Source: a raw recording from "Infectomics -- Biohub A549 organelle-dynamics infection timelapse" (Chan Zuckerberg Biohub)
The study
Live human A549 lung adenocarcinoma cells carrying fluorescent reporters are filmed over time on a combined label-free and light-sheet microscope, to follow organelles with and without flavivirus infection. With this marker there are 30 Zika virus fields (MOI 5, five wells) and 6 uninfected control fields (one well).

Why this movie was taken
It is one Zika field (MOI 5) of this systematic collection, not chosen for any event. Left: fluorescence, green = TOMM20 (mitochondria), magenta = pAL17 (viral infection reporter). The record does not describe pAL17's design; from general knowledge, such sensors are anchored in the endoplasmic reticulum and move into the nucleus once cut by the viral protease. Right: label-free phase of the same field, one plane. 61 frames, 30 min apart, from 5 h to 35 h after infection (taking the archive's hours post perturbation as the first frame); 0.227 µm per pixel. Fluorescence is a projection that may not span the cells' whole depth, shown with gamma 0.7 and fixed contrast; the brightest parts can saturate. Bleaching, drift and focus are uncorrected. Fields of one well can overlap.

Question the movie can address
Do the reporter's brightness and location, the mitochondria, and cell shape and number change over these 30 h, and if so when and in which cells?

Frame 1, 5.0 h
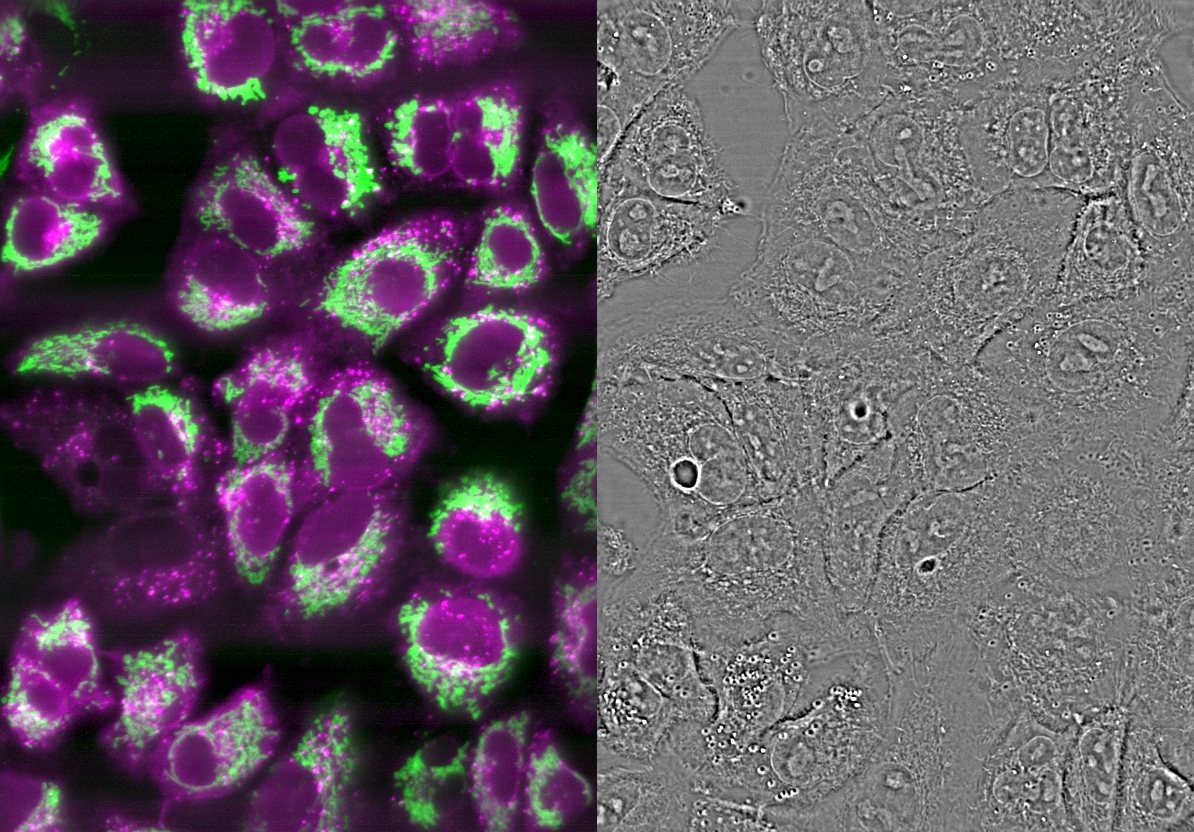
These A549 cells are lung epithelial tumour cells whose mitochondria are outlined by TOMM20, an import receptor in the outer mitochondrial membrane. Zika virus enters by endocytosis, and its RNA is translated at the ER into a polyprotein that the viral NS2B-3 protease helps to cut. If pAL17 is the usual kind of ER-anchored sensor, that cutting would release its fluorescent part into the nucleus. The movie can therefore test when each cell shows protease activity, and whether mitochondrial remodelling or cell loss follows.

At 5 h the cells still look healthy: they lie spread in a nearly continuous sheet with a few gaps, and phase shows intact nuclei with clear nucleoli. Mitochondria crowd around the nucleus, as fine tubules in many cells and as thicker clumps in a few; TOMM20 level varies widely, and one large cell shows almost none. pAL17 is diffuse in most nuclei and also sits in cytoplasmic puncta, perhaps endosomes or lysosomes, with juxtanuclear patches in two neighbours. This early nuclear signal is probably mostly baseline, so infection has to be judged by a rise within each cell. A few cells already carry refractile droplets or large vacuoles, one excluding the reporter, which cannot yet be attributed to virus.

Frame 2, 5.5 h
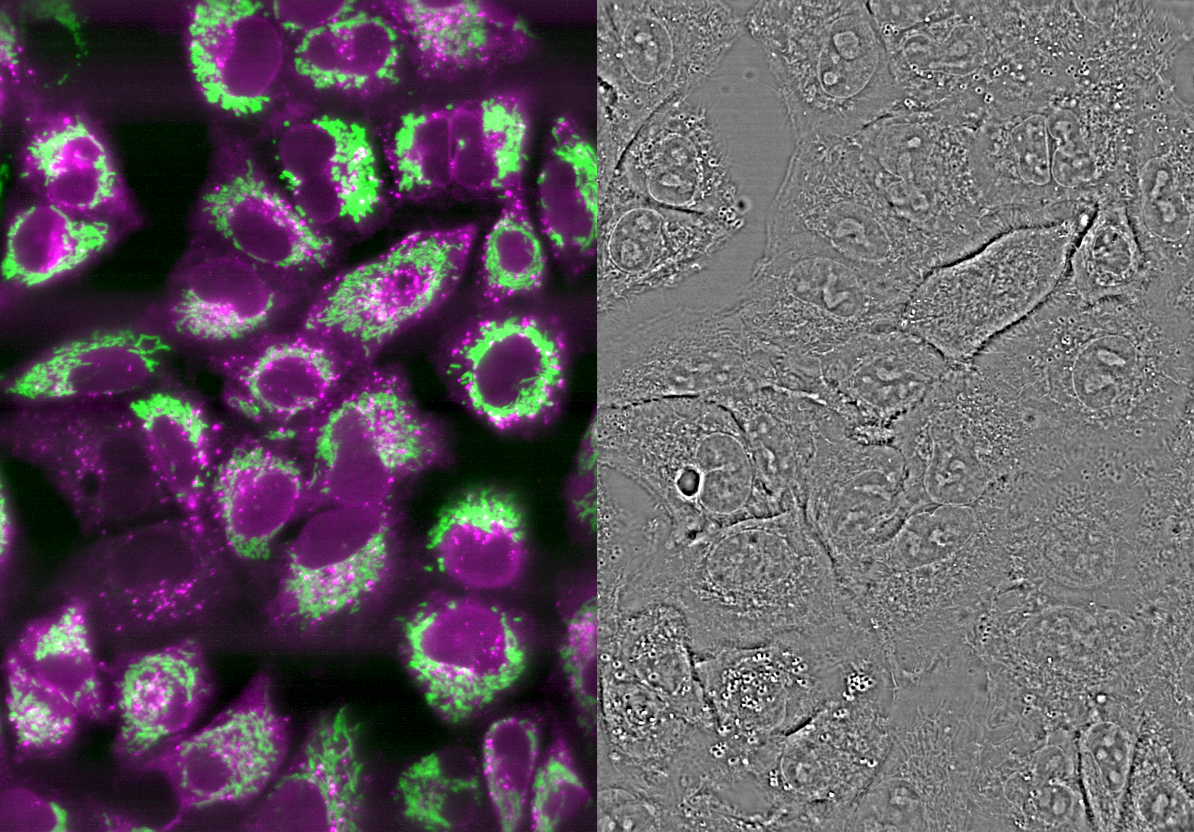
One cell near the centre has pulled in its margins and thickened, while its neighbours stay spread. Phase now shows it as a sharply bordered spindle with its nucleus hidden. Its mitochondria, which ringed the nucleus, spread as fine tubules through the cell body, and pAL17 puncta lie over the centre where the smooth nuclear signal was. Contraction of cortical actomyosin with loosened adhesion would produce this within half an hour. It may be rounding up for mitosis, but ordinary retraction during migration or early stress is possible, and no chromosomes are visible.

Two of the three large refractile vacuoles have disappeared from phase, and the one in the TOMM20-poor cell looks smaller. They may have shrunk or fused with other membranes, as macropinosomes can, though leaving the single focal plane would look similar; they need not be lasting damage. No cell shows a clear rise in nuclear pAL17, and mitochondria elsewhere keep their cell-specific forms, so there is no sign yet of protease activity.

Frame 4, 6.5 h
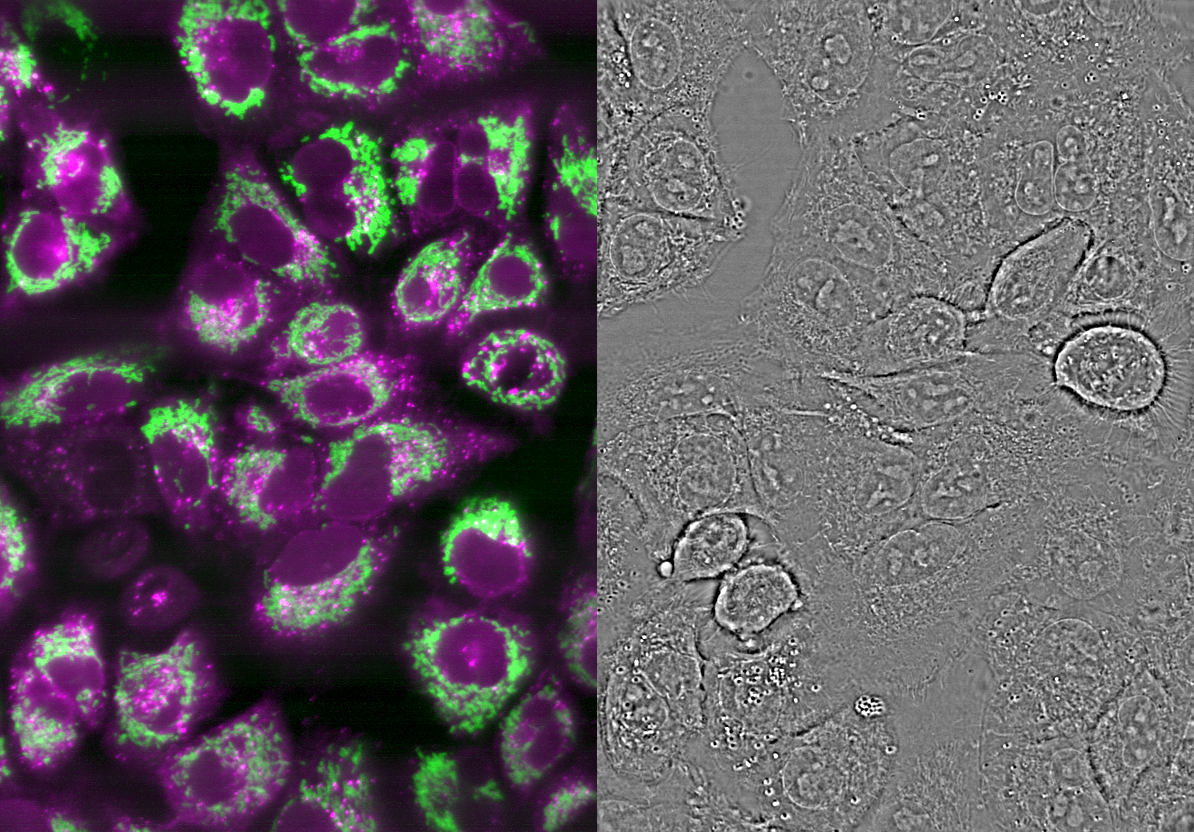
The cells are still cycling: two divisions complete in this hour and a third cell enters mitosis. The contracted spindle-shaped cell was indeed preparing to divide. By 6.0 h it is two small round daughters, each with a share of the mitochondria, and by 6.5 h they are re-spreading with nuclei visible again. The lower TOMM20-poor cell follows, contracting by 6.0 h and becoming two rounded, blebbing daughters by 6.5 h.

Beside them, the cell with the thick mitochondrial ring has rounded up on fine retraction fibres. Its smooth nuclear pAL17 has given way to a dark centre ringed by puncta, with mitochondria at the periphery. Probably the nuclear envelope has broken down, letting the nuclear pool disperse, while condensed chromosomes exclude the reporter. Nuclear pAL17 therefore changes with the cell cycle, and its return in daughters should not be read as protease activity.

Non-dividing cells show no convincing nuclear rise, so Zika, if present, has not yet blocked division in these cells.

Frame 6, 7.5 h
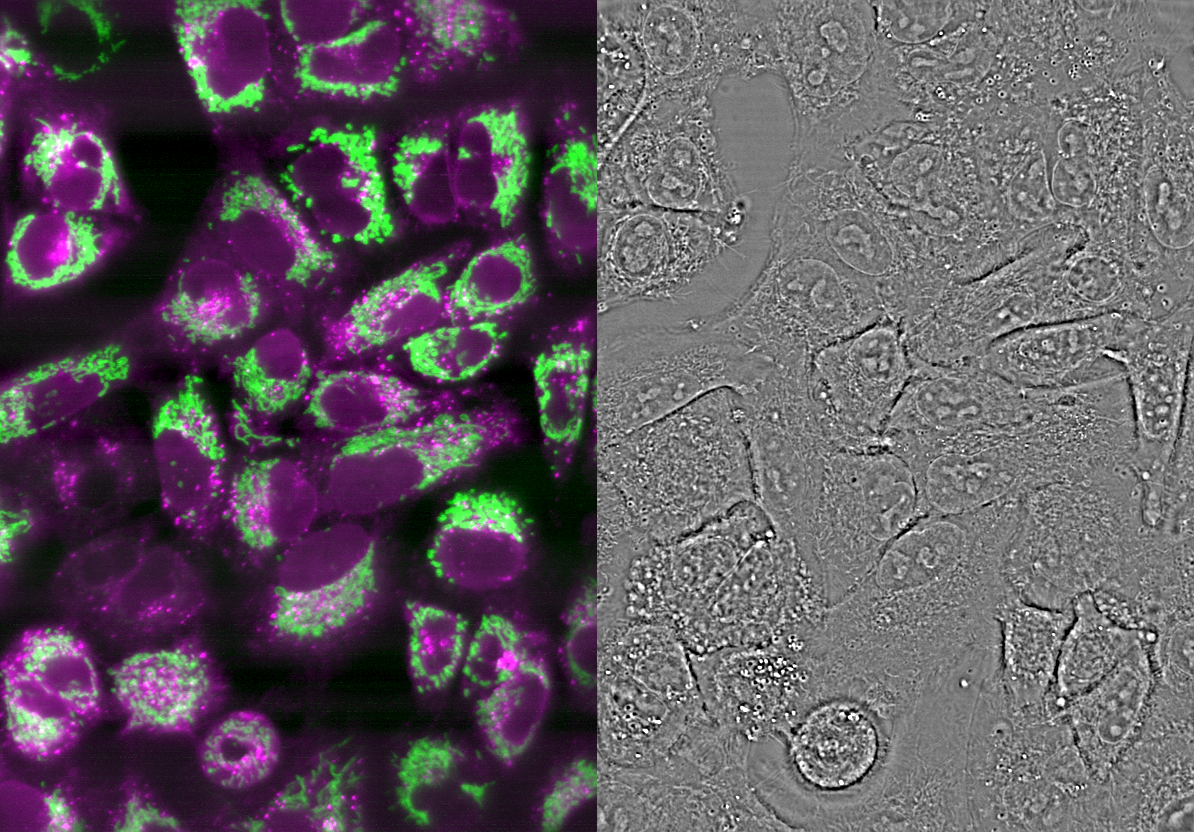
The sheet is still proliferating. The cell that rounded up on retraction fibres had split by 7.0 h, and its daughters flattened by 7.5 h. A cell with a broad perinuclear ring of mitochondria was still spread at 6.5 h, round at 7.0 h and two angular daughters at 7.5 h. A third, near the lower edge, is now round with a dark centre ringed by mitochondria and pAL17 puncta, probably early mitosis.

The daughters support a cell-cycle reading of nuclear pAL17. The newest pair has puncta but almost no smooth nuclear signal, whereas the older central daughters have regained it while mitochondria moved aside, probably as rebuilt nuclei import or retain the reporter. The TOMM20-poor daughters have re-spread with only dim nuclear signal and much granular cytoplasm. Beside them, a large pAL17-dim cell has become granular with its nucleus obscured, which could be premitotic thickening or stress.

Non-dividing nuclei show no clear rise, so protease activity remains undetected.

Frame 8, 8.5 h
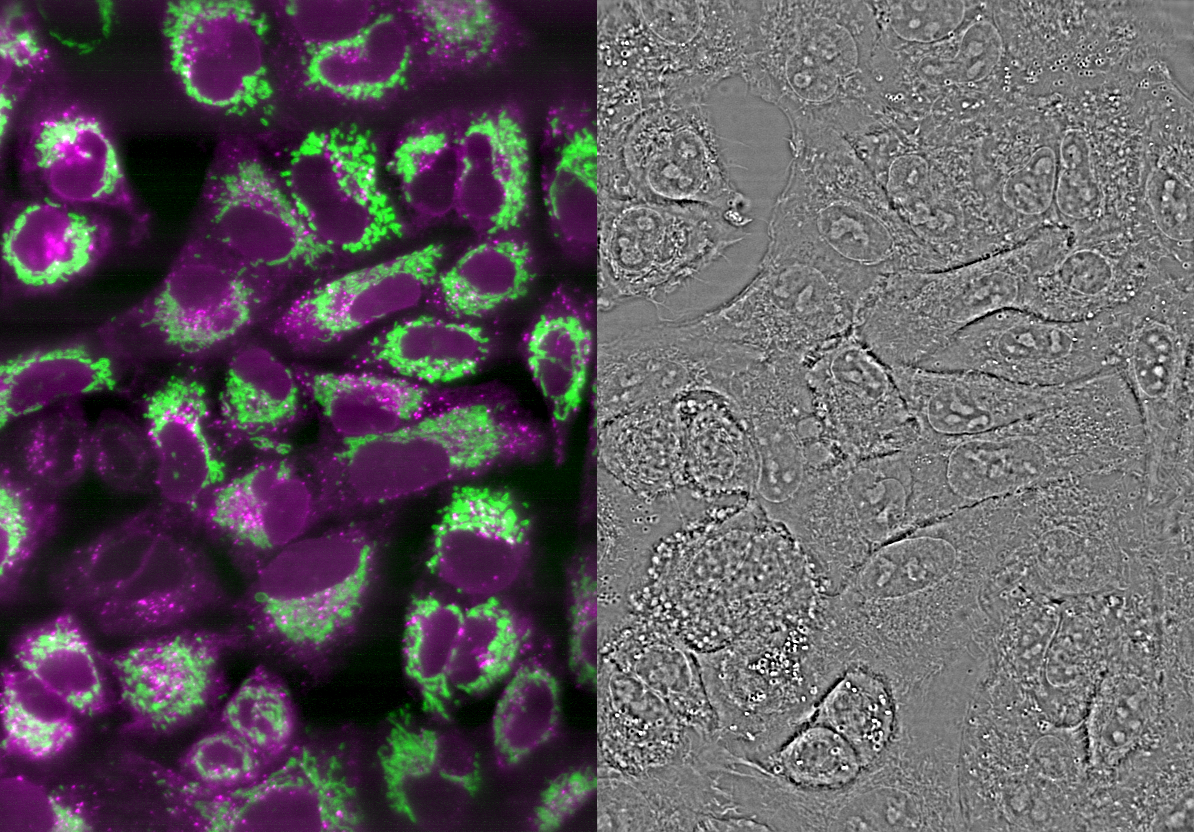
Mitosis continues, and the large pAL17-dim cell noted as granular at 7.5 h turns out to have been premitotic rather than sick. By 8.0 h it had rounded on retraction fibres, with reporter puncta around a dark centre, and by 8.5 h it was two granular daughters. The round cell near the lower edge had split by 8.0 h; its daughters are re-spreading, their nuclei still weak in pAL17 and closely wrapped by mitochondria.

The previous newest pair shows nuclear recovery again: smooth pAL17 filled both nuclei by 8.0 h as mitochondria cleared to their rims, and a bright reporter clump in one had dispersed by 8.5 h. This fast refilling fits import into rebuilt nuclei and needs no viral cleavage.

The older TOMM20-poor daughters have not settled normally. They stay pressed together, increasingly granular in phase with nuclei obscured, perhaps from thickening or stress; infection cannot be inferred. Non-dividing cells show no clear nuclear rise and keep their mitochondrial forms.

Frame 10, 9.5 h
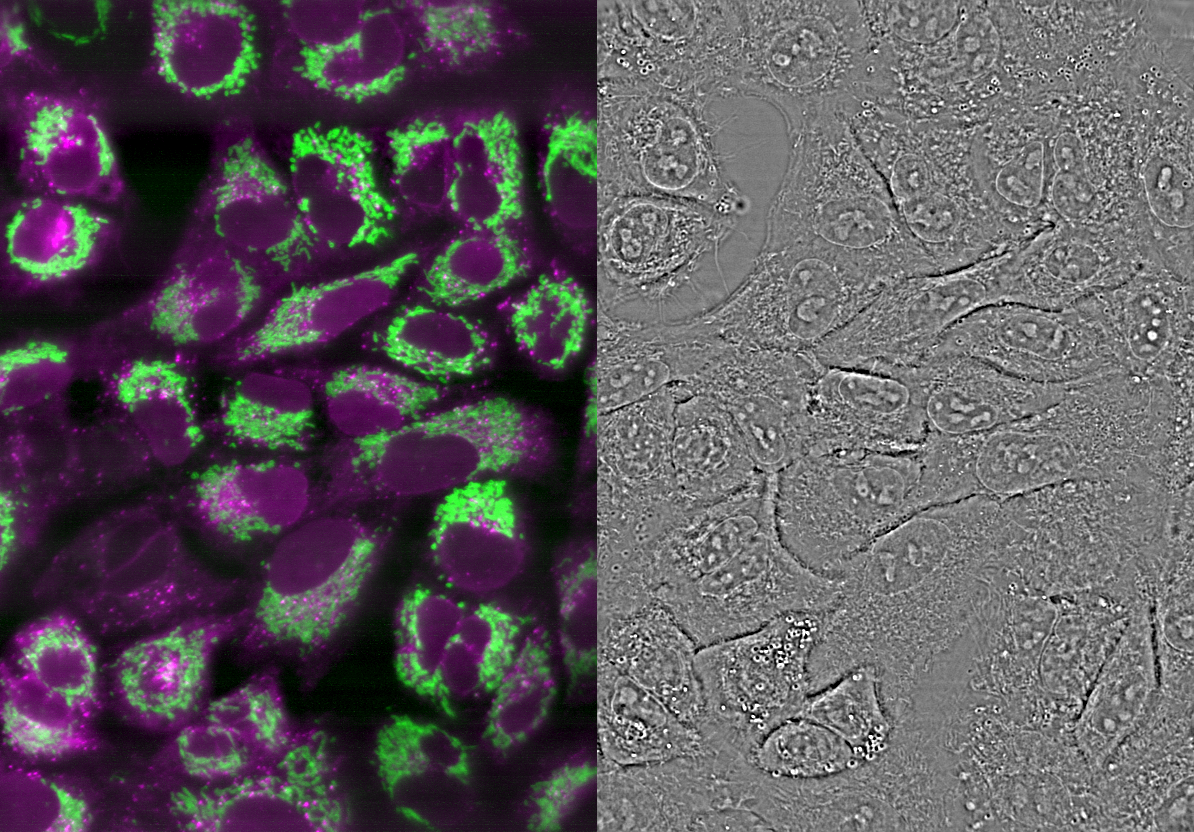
The last dividing cells are settling back into the sheet, and no cell newly rounds up for mitosis in this hour. The older TOMM20-poor pair flattens sharply by 9.0 h: its dense granularity clears and two nuclei with nucleoli appear in phase. This corrects my suggestion of stress, since the granularity was mostly temporary thickening. The nuclei abut within what looks like one outline, so cytokinesis may have failed, leaving a binucleate cell, though closely apposed sisters remain possible. The newer pAL17-dim daughters spread on the same schedule, probably as actomyosin relaxes and adhesions re-form.

In the central sheet, mitochondria shift with cell shape: the slanted spindle cell narrows, drawing them toward its tips, and its mitochondria keep their tubular form. One of the two neighbours with juxtanuclear pAL17 patches loses most of its patch while the other keeps it, so the patch is dynamic. Neither this nor any convincing nuclear rise indicates protease activity yet.

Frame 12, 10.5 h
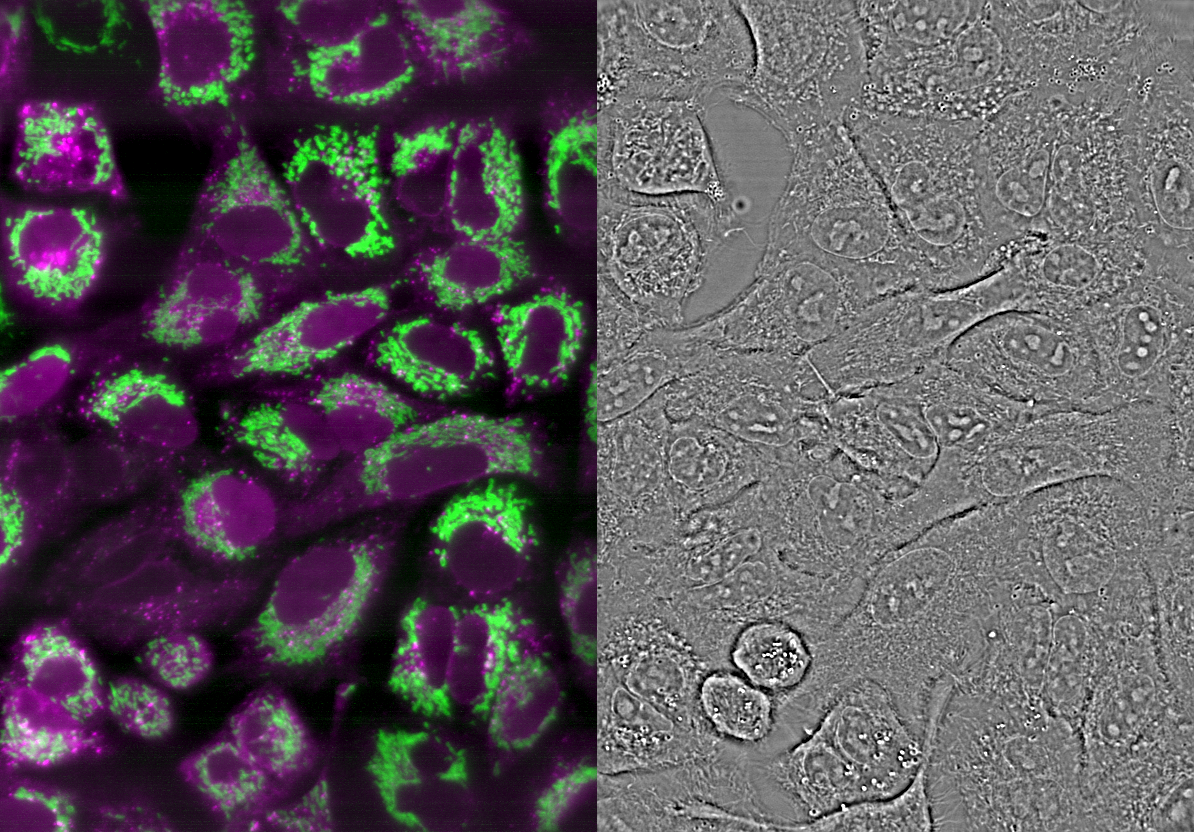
Two things happen in this hour: division resumes, and the first nucleus gains reporter without dividing. A droplet-filled cell near the lower left was spread at 9.5 h, rounded by 10.0 h and two tight, round daughters by 10.5 h. Both carry refractile droplets and dispersed mitochondria, so the droplets did not block mitosis. The mother's bright central pAL17 cluster gives way to scattered puncta, as expected if its juxtanuclear membranes fragment and are shared out.

Beside the gap, the upper patch-bearing neighbour regains a pAL17 cluster by 10.0 h, then thickens into an angular, granular cell with its nucleus hidden by 10.5 h. It is probably approaching mitosis, though stress remains possible. A lower-edge cell retracts, leaving a thin process containing some mitochondria.

The elongated cell at the left edge stays spread, yet pAL17 in its nucleus nearly doubles between 9.5 and 10.5 h and now exceeds the signal around its mitochondria. In uninfected fields of this set nuclei stay near 0.7 of the cytoplasm, so early viral cleavage is the likeliest cause. In dengue-infected cells a similar ER-anchored sensor began moving to the nucleus at about 8 h (PMC9640912). A single cell does not settle it.

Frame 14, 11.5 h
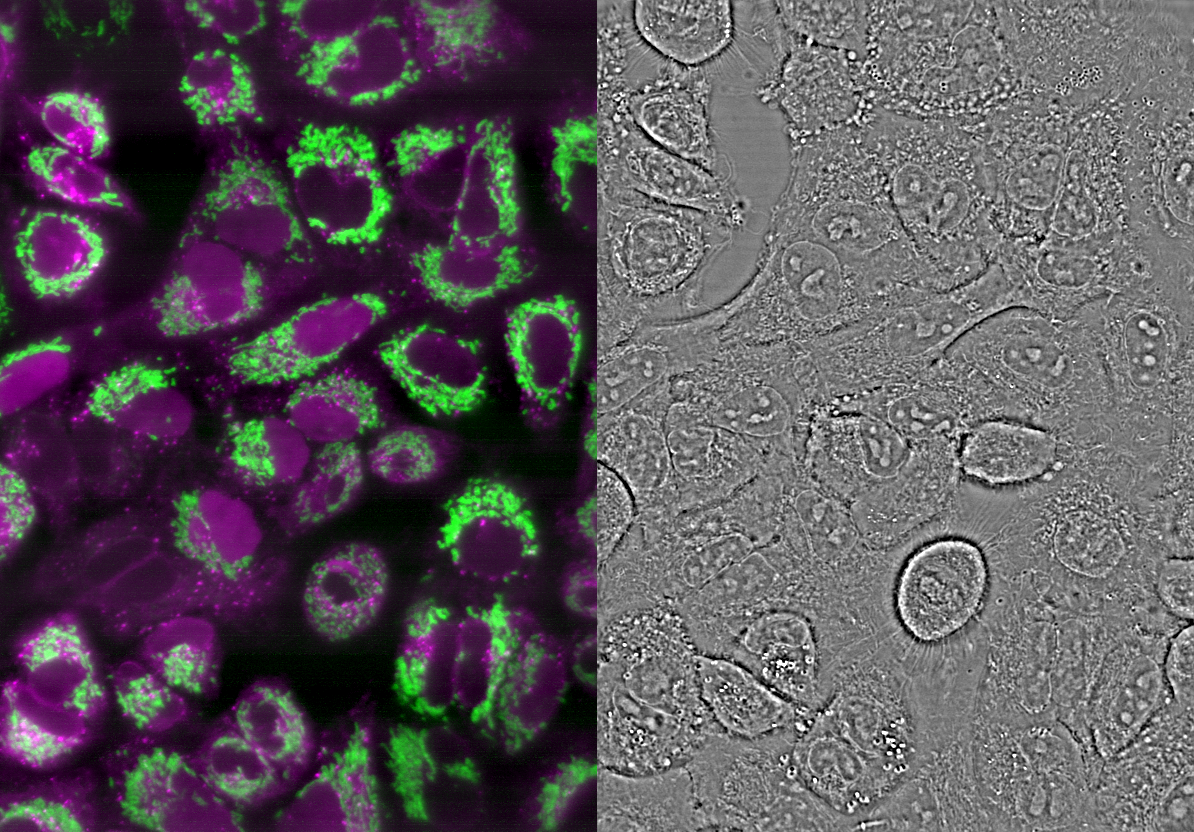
Mitosis sweeps through the sheet: three mothers split and others round up, so many of these cells can still complete the cycle at 11.5 h. The patch-bearing cell beside the gap was premitotic, not stressed: by 11.0 h it is a blebbing, constricting pair, and by 11.5 h two spread daughters each hold a bright pAL17 cluster, so its juxtanuclear material was shared or rapidly reassembled. The broad central cell with arched mitochondria is rounding at 11.0 h, a cell at the upper edge is in metaphase, and both have divided by 11.5 h. Another central cell has now rounded on retraction fibres, its mitochondria dispersed around a dark centre, probably condensed chromosomes; the TOMM20-dim cell at the upper left is also rounding.

The droplet-bearing daughters re-spread, and the upper one refills its nucleus with pAL17 as its mitochondria gather to one side.

The left-edge cell goes on filling its nucleus without rounding: the signal is more than double its 9.5 h level. A slow, one-way rise in a spread cell differs from the quick refilling of daughters and is what protease cleavage would give. The slanted central nucleus and a few spread neighbours also look brighter; in them nuclear shape or depth could still explain it.

